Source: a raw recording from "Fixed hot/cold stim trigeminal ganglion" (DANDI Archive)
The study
The authors image larval zebrafish by two-photon microscopy while flowing water is warmed and cooled in a fixed sequence, to ask how neurons of the trigeminal ganglion, which holds the somatosensory neurons of the head, respond to heat and cold. The study description also names the lateral hypothalamus.

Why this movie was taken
It is one of many recordings, with several planes per fish, not chosen for its content. It shows fish 98 (6 days old, nac -/-; Elavl3-H2B:GCaMP6s), plane index 3, aimed at the trigeminal ganglion; neighbouring brain and ganglia may be in view, and nothing is labelled. Nuclear GCaMP6s brightens as calcium rises. Single panel, fixed contrast, 0-1073 s, 198 frames, each averaging 5.4 s, so fast events are blurred; 0.434 µm pixels, field about 167 µm. Water: 24.5 °C at 0 s, 19.1 at 79 s, 25.0 at 113 s, 29.5 at 172 s, 28.0 at 195 s, 32.4 at 225 s, 30.0 at 268-320 s, 18.3 at 416 s, 18.0 at 497 s, 24.0 at 536 s, 25.1 at 628 s, 30.9 at 659 s, about 30-31 until 758 s, 24.1 at 869 s, 18.3 at 924 s, 18.1 at 970 s, 26.8 at 1023 s, 24.9 at 1053 s, 30.2 at 1073 s. Motion and bleaching are uncorrected; sideways or depth shifts can mimic activity.

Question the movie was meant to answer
Does nuclear calcium in these cells change with water temperature, and if so in which cells and when?

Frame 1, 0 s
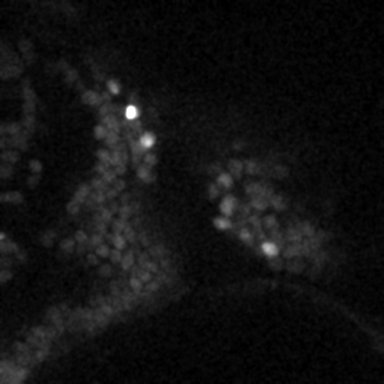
This plane most likely holds two neural populations: a loose island of large nuclei, probably the trigeminal ganglion, and, across a dark gap, a dense band of small nuclei that is probably the lateral edge of the brain. The assignment rests on position and packing, since nothing is labelled; the dark, curved space beside them could be the eye or the ear.

In larval zebrafish, trigeminal neurons send peripheral endings into the skin of the head and central axons into the hindbrain. From other work, some carry heat-gated channels such as TRPV1 or TRPA1; how the fish senses cooling is less settled. Channel opening depolarises the neuron, spikes open voltage-gated calcium channels, and calcium reaches the nucleus, where H2B-GCaMP6s reports it slowly. The warming and cooling sequence will test which neurons follow absolute temperature, its change, or neither.

At 24.5 °C, before the first cooling, most nuclei are dim. One ganglion neuron on the margin facing the curved space stands out, with several moderately bright neighbours, and two nuclei on the lateral side of the brain band are brighter still, one saturated. These cells may be tonically active, but one frame cannot separate high calcium from strong expression or better focus.

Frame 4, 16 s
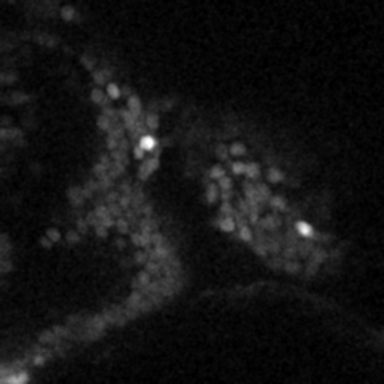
The tissue has most likely moved in depth relative to the imaging plane, so the focus now samples partly different neurons, and none of these changes can yet be called a response to cooling. Within 16 s the ganglion's nuclei rearrange and new ones come into view along its edge, while the brain band changes outline and sharpens. Calcium cannot do that.

The brightest brain nucleus fades by 11 s, leaving dimmer nuclei of different shape around its site, and the ganglion neuron that stood out beside the curved space fades too. Both probably left focus, so neither fading shows that firing stopped. The second bright brain nucleus brightens as its neighbours sharpen. On the opposite margin of the ganglion, one neuron emerges by 11 s and is very bright at 16 s; it may simply be entering focus already bright, though a calcium rise is possible. These cells need a stable plane before their activity can be compared with temperature.

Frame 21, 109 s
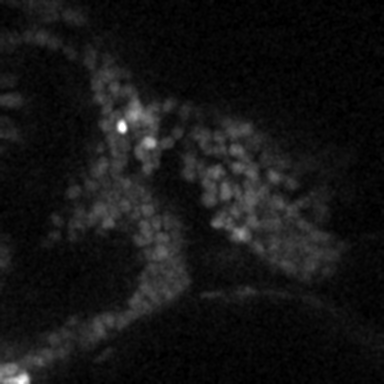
The clearest change as the water cools is in the brain: a few neurons at the narrow end of the band brighten from about 43 s and saturate at 76-92 s, around the coldest point (19-22 °C). They were much dimmer at 16 s, near 24 °C, in a closely similar view, so their calcium probably rose with cooling, though they dim by 98 s as the view changes.

A few ganglion neurons also fire, one by one, then recover. By 49 s a neuron on the margin facing the brain, one deeper in the ganglion and at least one on the far side have brightened. The first peaks near 65 s and fades by 76 s, while an interior neuron lights briefly at the coldest point. By 93 s, in rewarming, most are dim. The views at 33, 49 and 109 s look alike and only at 49 s are these neurons bright, so focus alone is a poor explanation. Falling temperature or spontaneous firing could drive them; one cooling cannot decide.

The lateral ganglion neuron that was bright at 16 s is dim at 93 s in a similar view, which makes a calcium rise likelier than I suggested. A brain nucleus is intensely bright at 109 s, as the water rewarms, but not in the similar view at 33 s. It is a candidate for a warming-related or spontaneous event.

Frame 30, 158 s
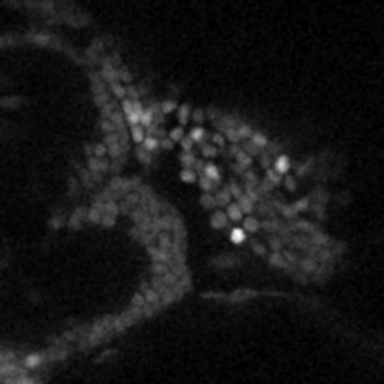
Individual ganglion neurons probably change their nuclear calcium separately as the water slips from 25 to 24 °C by 137 s and then climbs to nearly 29 °C; there is no shared rise across the ganglion. The plane shifts again before 120 s, then mostly alternates between two close views, so I compare only like with like. The neuron on the margin facing the curved space is fairly dim at 125-131 s and strongest at 158 s in a matching view, so its calcium probably rises. A deeper neuron is brightest at 131 s, during the slight cooling, much dimmer by 142 s as warming starts, and bright again at 158 s. On the far margin, one neuron fades after 120 s, its neighbour brightens briefly at 142 s, and another lights only at 158 s.

The rising neuron is a candidate warm-sensitive cell, but it was already bright at 120 s, so spontaneous firing remains possible. The deeper neuron fires in both directions of change, so neither warmth nor cooling alone explains it.

In the brain, the narrow-end cluster that lit in the cold is still bright until about 135 s, then fades while the views stay comparable. That fits loss of a cold-related drive. The brain nucleus bright at 109 s vanishes as the view shifts, so its event cannot be timed.

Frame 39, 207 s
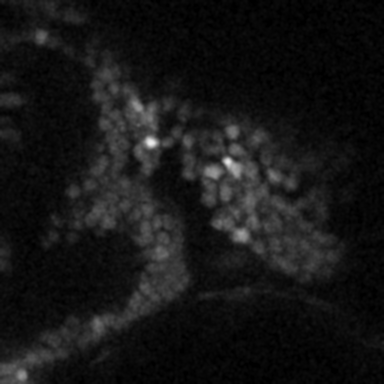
Ganglion neurons keep changing calcium one by one as the water reaches 29.5 °C, slips to 28 °C and starts to rewarm. The candidate warm cell beside the curved space stays very bright through 174 s, near the warm peak, then is slightly dimmer at 191 s in a view close to that at 158 s. Its calcium probably fell a little, which fits warmth sensitivity but equally adaptation or the end of spontaneous firing. It has not recovered at 207 s, when a depth shift makes the comparison unsafe.

An interior neuron near it lights at 163-169 s, so brief bursts also occur. On the outer margin, the neuron bright at 158 s fades by 174 s, while another rises at 185 s and peaks near 191 s during the slight cooling. At the ganglion's far end, one or two small nuclei and a haze around them brighten for a single frame at 180 s, just after the warm peak. A nucleus in the cluster between brain and ganglion brightens from about 180 s and remains bright in several views, though its brightness may depend on depth. The deep pair bright at 207 s may be active or newly in focus.

The cold-lit cluster at the narrow end of the brain band keeps fading through 29 °C while the view is steady, so focus is a poor explanation and falling calcium is likely.

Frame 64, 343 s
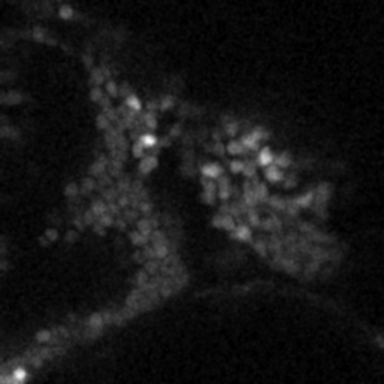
The hottest water, 32 °C, is met by the first group response of the recording: at 223-229 s at least four or five nuclei at the ganglion's far end brighten together, then fade by 245 s. Nearby frames in similar views show them dim, so calcium probably rose in the group. Heat could drive it; a movement or touch at that moment could too.

Elsewhere neurons follow separate schedules. A brain-facing neuron peaks at 218 s and an interior neuron is intense from 212 to 234 s, as the water heats. A thin elongated nucleus on the outer side lights at 223-234 s and again at 272-283 s, only in water at or above 30 °C so far. At a steady 30 °C a brain-facing neuron saturates from 283-289 s, two near it flare at 289 s, and the interior neuron fires again from 300 s. Bursts at constant temperature argue against simple thermometers; shared touch, movement or spontaneous firing could explain them.

An outer-margin neuron is dim at 207 s, very bright from 240 to 332 s and weaker at 343 s as cooling proceeds. It is a candidate for sustained warmth sensitivity, but the plane has moved to a depth where it may simply be in focus. The cell beside the curved space stays only moderately bright at the hotter peak, which weakens its case. The intense nucleus between brain and ganglion stays bright throughout.

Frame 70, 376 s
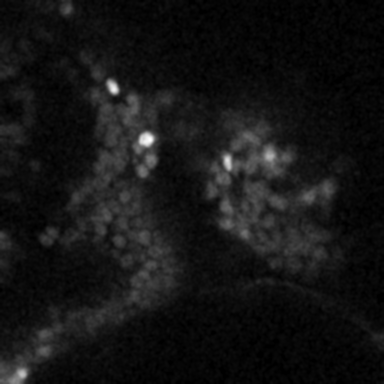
As the water cools steeply, from about 27 to 23.5 °C, one ganglion neuron and one brain neuron probably raise their calcium, while the ganglion as a whole does not. The ganglion neuron lies near the brain-facing margin: it is faint at 370 s and very bright at 376 s, while its neighbours change much less, so focus alone is a poor explanation. Falling temperature could drive it, but its site also lit during warming at 207-223 s and at a steady 30 °C near 290 s. If this is one cell, it is not specific to cooling, and spontaneous bursts are the simpler reading.

The brain nucleus, at the end of the band opposite its long narrow arm, brightens from 359 s and is intense at 370-376 s, near 24 °C. Slow drift in depth could contribute, as neighbouring nuclei also change shape.

A bright outer-margin ganglion neuron, at the site of the sustained-warmth candidate, dims steadily. That fits loss of warm drive, but other ganglion nuclei also fade as the plane drifts. The nucleus between brain and ganglion stays intense despite cooling, again showing no clear temperature tracking.

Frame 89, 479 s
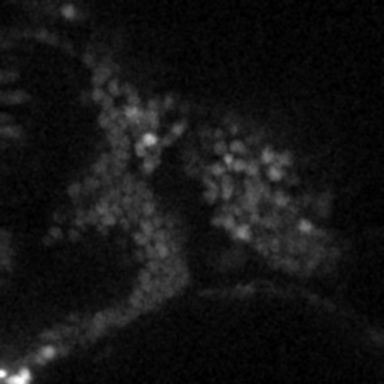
As the water settles near 18 °C, the ganglion shows few bright neurons, while neurons at the narrow end of the brain band light up again. That cluster is faint around 414 s, brightens from about 425 s and is saturated from 452 s onward, as in the first cooling, so a cold-related drive with a delay is plausible. The plane also shifts between 440 and 463 s, so part of the rise may be focus.

The ganglion's quietness is also uncertain, because this depth exposes different cells and the brain band dims with it. The brain-facing neuron that was very bright at 376 s is already dim by 381 s, while the water is still cooling. It therefore fired briefly; a response to falling temperature remains possible, but so does a spontaneous burst. A neighbour is modestly brighter at 409 s and dimmer by 425 s.

The bright outer neuron keeps fading to 425 s, consistent with lost warm drive, though focus is uncertain. During the cold hold, a neuron toward the ganglion's far end jumps to intense at 463 s and is much weaker by 479 s. The site is the one lit at 16 s and the view barely changes at the onset, so this looks like a repeated spontaneous or touch-related burst.

The front brain nucleus is dim by 387 s, so its event was transient. The nucleus between brain and ganglion dims after 447 s along with the drift, so a calcium fall is unproven.

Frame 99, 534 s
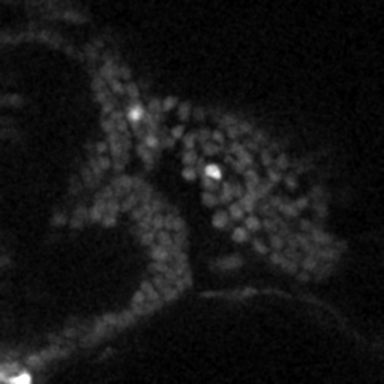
Two ganglion neurons, one facing the brain and one facing the curved space, probably raise their calcium together as rewarming begins, then diverge. Both are very bright at 507 s, when the water is only about 19 °C, while most neighbours stay dim. The one facing the curved space was already brighter at 490 s, during the cold hold, so warming did not start its activity; it fades through 523 s and is modest by 534 s. The other dims by 517 s, then its site is intense again at 528-534 s, as the water passes 22-24 °C. If this is the same cell, it fired twice during warming, but its site also fired during the first cooling and at a steady 30 °C, so rising temperature is not required. Movement or spontaneous firing could explain the shared flare.

The narrow-end brain cluster stays saturated through the end of the cold hold and on to 534 s, outlasting the cold. Slow calcium decay or a drive that adapts slowly would fit.

A nucleus on the lateral side of the brain band brightens at 523 s and is stronger at 534 s, possibly a warming response. The long-bright nucleus between brain and ganglion is weaker by 534 s. Both changes overlap with drift that brings more ganglion nuclei into focus.

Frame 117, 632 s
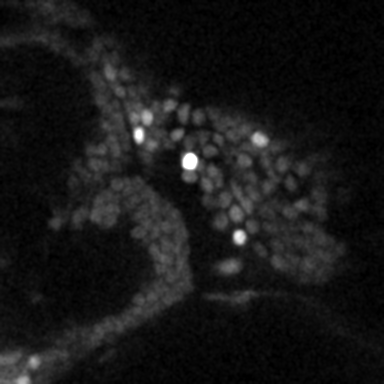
A nearly steady 24-25 °C does not silence the ganglion, so its neurons are not simply reporting a temperature change. The neuron that flared at 534 s fades by 566 s, recovers weakly around 594-599 s and is dim by 615 s, so its strong burst did not last. The neuron on the margin facing the curved space brightens again from 539 s, as rewarming levels off, and stays high through 632 s. Sustained drive after the warming step is possible, but so is tonic firing. As this is probably the earlier warm candidate, similar brightness near 25 °C in a view like that at 174 s weakens a heat-threshold explanation.

An outer-margin neuron begins to brighten at 605-610 s, before the next warming, and is stronger at 632 s. A brain-facing neuron goes from dim to saturated in the frame starting at 626 s, just as the steady hold ends, while its immediate neighbour hardly changes, so a calcium rise is likely. It probably fires spontaneously, since the water has barely begun to warm.

In the brain, a nucleus on the lateral side saturates at 539-545 s and then fades unevenly. The narrow-end cluster declines slowly from its cold peak over this hold. A nucleus between brain and ganglion is intense at 632 s; its site also lit near 556-561 s, so it may fire repeatedly, though a depth shift may contribute.

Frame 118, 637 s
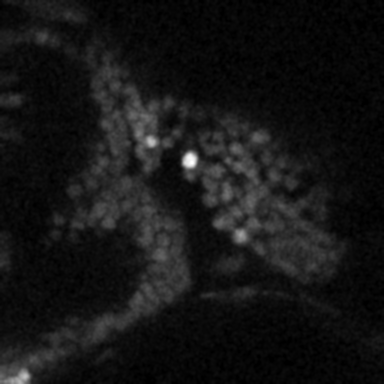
The brain-facing ganglion neuron that lit up at 626 s keeps its nuclear calcium high as the water warms to about 27 °C. It stays by far the brightest ganglion nucleus even though the plane has shifted in depth again and its immediate neighbour is dimmer, so its slight fading could be loss of focus or the start of calcium decay. H2B-GCaMP6s decays over seconds, so this could be continued firing driven by warming or the tail of one spontaneous burst; 5 s cannot separate them.

The neuron beside the curved space and the outer-margin neuron both dim sharply. Nuclei throughout the ganglion and brain band change shape and packing at the same moment, so both cells probably lie partly out of focus, and warming has not been shown to silence them. The intense nucleus between brain and ganglion is gone, with a weaker one nearby that may be a different cell, so the depth shift may have removed it from view.

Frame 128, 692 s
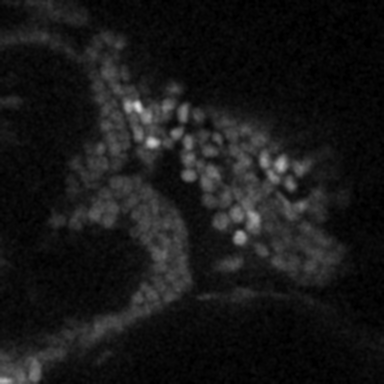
As the water climbs from about 27 °C to a 30-31 °C plateau, the ganglion still has no shared heat response; individual neurons take turns. The saturated brain-facing neuron is only moderate by 643 s and dim by 664 s, so its burst ended during warming. A neighbour deeper in the ganglion is bright at 648-654 s, then dim by 664 s, as expected of a neuron driven by rising temperature or firing spontaneously. An interior neuron near the curved space lights at 686 s.

The thin elongated nucleus on the outer side behaves differently: it lights at 659-664 s, is intense at 670-681 s and fades by 692 s. It is at the site, and has the shape, of the one that lit at 223-234, 272-283 and 310 s, each time at 30 °C or more. It stayed dim at 24-25 °C in views close to this one, so calcium rather than focus explains its flares. It is the best heat candidate in the ganglion so far, although it stops while the water is still at 30 °C and its shape leaves its cell type uncertain. A depth shift at 692 s reveals several outer nuclei, but its fading had already begun.

Between brain and ganglion, a pair of nuclei and one farther along brighten during the plateau, possibly from sustained warmth, though drift contributes. The narrow-end brain cluster is weak in the heat.

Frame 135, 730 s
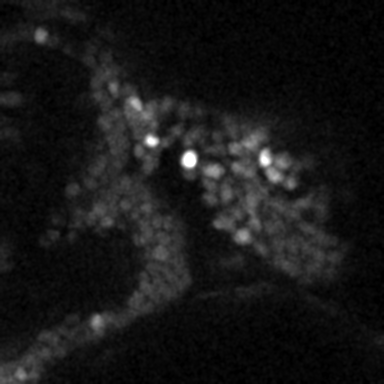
Individual ganglion neurons keep firing in turn while the water stays near 30-31 °C, so a temperature change is not needed to drive these bursts. An interior neuron near the margin facing the curved space peaks at 703 s and fades. Another, deeper in from the brain-facing margin, is intense at 719 s and only moderate by 724 s. A neuron on that margin, dim at 719 s, is saturated at 724-730 s. Depth drifts gradually, but its neighbours look much the same from 719 to 730 s, so its calcium almost certainly rose. The same site burst at 289-294 s in a steady 30 °C and at 626 s near 25 °C, so it fires repeatedly without a temperature step. Bursts this staggered suggest spontaneous firing or separate local inputs, although steady heat could raise the firing probability.

An outer-margin neuron behaves differently: it climbs from 692 s, is saturated by 708 s and remains bright through 730 s. It is the site that stayed bright at 240-332 s, so it is bright in both long hot periods. Sustained heat drive is plausible, but it lights late on the plateau and only as the plane returns to the depth of the earlier hot period, so focus may account for much of it. A nucleus between brain and ganglion also becomes intense with that drift.

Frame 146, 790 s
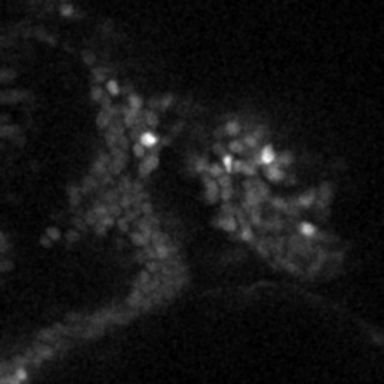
Ganglion neurons keep bursting one at a time as the hot plateau ends and cooling begins, with no shared shutdown. The saturated brain-facing neuron is already moderate by 741 s and dim by 752 s, while the water is still near 30 °C, so heat alone did not sustain its firing. An interior neuron nearer the curved space is intense at 735-741 s and weak by 752 s. A brain-facing neuron and a small compact nucleus beside it flare near 768 s, and the compact one is bright again at 784-790 s, at 27 °C, so its firing continues into the cooling.

An outer-margin neuron on the brain side rises by 746 s, peaks at 752-763 s and fades through 790 s. Loss of heat drive would fit, but so would a longer spontaneous burst. The outer-margin heat candidate dips around 752 s and is saturated again at 768-784 s, while the water cools, which weakens its case as a heat sensor, although slow calcium decay or focus may contribute.

The intense nucleus between brain and ganglion again ignores the change. A nucleus toward the ganglion's far end is bright at 784-790 s, at the site lit at 16 and 463 s. It was dim in the similar view around 350 s, so a calcium rise is likely; its bursts at 24, 18 and 27 °C favour spontaneous firing or touch.

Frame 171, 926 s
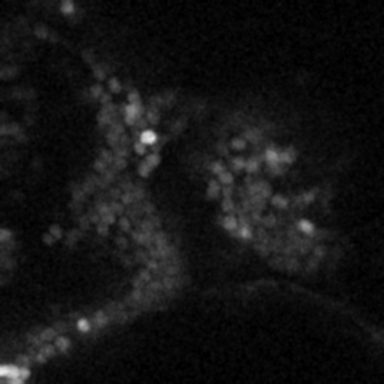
As cooling continues, the ganglion first goes quiet, then a few neurons fire again near the cold end, while a brain cluster lights strongly. From 812 to 861 s, while the water falls to about 24 °C, no ganglion neuron is intense. The small compact nucleus toward the brain side flickers weakly and is dim at 861 s in a view close to 790 s, so its calcium probably fell. Lost heat drive could explain this lull, but the depth has also shifted and the brain band dims with it.

A brain-facing neuron then brightens weakly at 882 s, and an interior neuron, dim at 882 s, saturates at 893 s and fades by 910 s. The outer-margin heat candidate relights at 888-904 s, in 20-22 °C water that is still cooling, so simple heat sensing is unlikely. The far-end neuron, dim at 812-833 s, is bright at 926 s in a similar view, so its calcium probably rose; cooling or spontaneous firing could drive it.

In the brain band, the front nucleus flares at 855-866 s; it also fired at 370-376 s, and both times the water was cooling through about 24 °C. The cluster at the narrow end brightens from about 866 s and is intense by 926 s, well above its level at 836-850 s in a similar view. It is the third cooling in which this cluster lights, which makes a cold-related response likely. The nucleus between brain and ganglion stays bright.

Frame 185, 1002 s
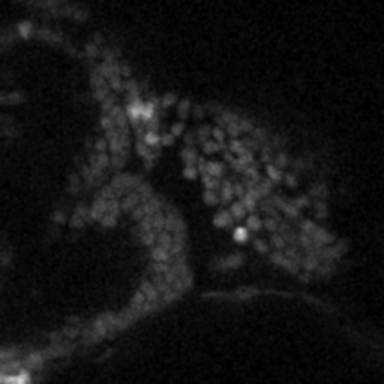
The ganglion again looks quiet in steady cold, then a few neurons fire as rewarming begins, while the brain's narrow-end cluster does the opposite. The far-end ganglion neuron, bright at 926 s, is dim by 953 s while the water stays near 18 °C, then relights at the same site at 986-991 s, as the water warms through 21-23 °C. It may respond to temperature change in either direction, or fire spontaneously; a cooling-only response now looks less likely. An interior neuron near the curved space flares only at 986 s, and a brain-facing neuron brightens modestly at 991 s, though slight drift has begun reshaping its neighbours. The outer-margin neuron has largely faded by 953 s.

In the brain band, a single nucleus fades by 937 s, whereas the narrow-end cluster stays intense through the cold hold, is strongest at 975-980 s, as rewarming starts, and weakens from 986 s. As it also lit in both earlier cold periods, sustained cold drive is more plausible than tonic firing, but its final decline overlaps with drift and cannot be timed to warming.

By 1002 s a large depth shift exposes many more ganglion nuclei. The bright neuron facing the curved space, the pair between brain and ganglion, and the dimming of the long-bright nucleus beside it therefore cannot be assigned to warming.

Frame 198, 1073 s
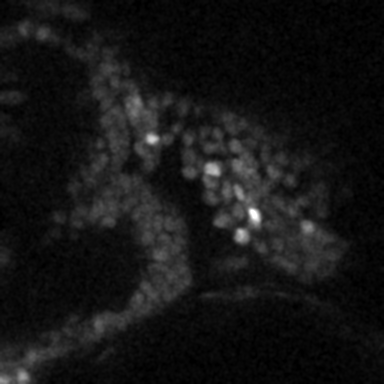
Several ganglion neurons fire in sequence through the two warming steps, again without a shared response. A brain-facing neuron saturates at 1019 s, near 27 °C, stays so to 1035 s across different views, and is only moderate by 1051 s, as the water slips back to about 25 °C. The same site burst at 283-310 s in a steady 30 °C, so a warming step is not needed. Its adjacent neighbour has brightened by 1046-1051 s and is stronger at 1073 s. As the water heats to 28-30 °C, an elongated interior neuron near the curved space saturates from 1068 s, and one toward the far end lights at 1073 s in a view like 1062 s, so calcium rises are likely. The interior site has fired mostly in warm or warming water, but also once near 19 °C at 76 s. Rising temperature may drive these cells, but spontaneous bursts remain possible. The neuron facing the curved space stays bright through both directions, as it has mostly when this depth is in view.

The views at 1002 and 1051 s match closely, so I was too cautious about the brain–ganglion pair: its brightness has gone by 1051 s, so it was probably active. The long-bright nucleus beside it recovers, and the narrow-end brain cluster stays well below its cold level.

Overall, the ganglion shows individual, weakly repeatable activity and no confirmed thermometer neuron.

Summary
Trigeminal neurons innervate the head skin and carry touch, heat and cold signals to the hindbrain; spiking lets calcium into the nucleus, where GCaMP6s reports it slowly. The ganglion (identified by position, as nothing is labelled) never responded as a whole. Its neurons mostly burst one at a time: in the first cooling (49-76 s), in warmth (158-343 s), at a steady 24-25 °C (534-632 s), on the 30-31 °C plateau (686-768 s) and in the last cooling and warming (882-1073 s). The exception was a group at the ganglion's far end that brightened together at 223-229 s, at the 32 °C peak. Few bright ganglion neurons were seen in cold (405-500, 925-975 s). Neurons at the narrow end of the brain band did the reverse: they lit in all three cold periods and faded in warmth. The plane shifted in depth partly in step with temperature, showing different cells in cold and warmth, so quietness in the cold is uncertain.

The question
Partly. Nuclear calcium changed in individual cells, and two signals followed temperature, though cause was not shown. The narrow-end brain cluster peaked at 76-92 s, 452-534 s and 926-980 s; it faded from 24 to 29 °C with the view steady (114-200 s) and was brighter at 18 °C than at 25 °C in similar views. The far-end group flared at the heat peak; in another plane of this fish a group there did so twice, on reaching about 31 and 30 °C. Most ganglion bursts did not follow temperature. One brain-facing neuron saturated at about 290, 626 and 724 s, in water held near 30, 25 and 31 °C. Another site fired in cooling, in warming and at constant temperature. A thin outer nucleus lit only at 30 °C or more (223-310, 664-686 s) but stopped on the plateau. A second outer candidate was bright in both hot periods, but relit at 21 °C and depended on focus. Motion-corrected, repeated trials are needed.

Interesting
1. Far-end nuclei fired together at the heat peak. They may share heat sensitivity, or a movement or touch may have driven them. I am confident of the flare, not of the cause or cell type. Repeated heat steps with tail tracking, and a trigeminal marker, would test this.

2. The narrow-end brain cluster repeated in all three cold periods and outlasted the second. It may be central neurons with a slow cold drive. Confidence is moderate, because the cluster lies at the edge of the view and depth varies. Repeated cold steps in image volumes, before and after trigeminal ablation, would test it.

3. The nucleus between brain and ganglion, and the neuron beside the curved space, looked tonically active, but the brightness of both mostly followed the depth of the view. Strong expression or steady firing, seen only in focus, would explain this. A calcium-insensitive nuclear reference would separate them.

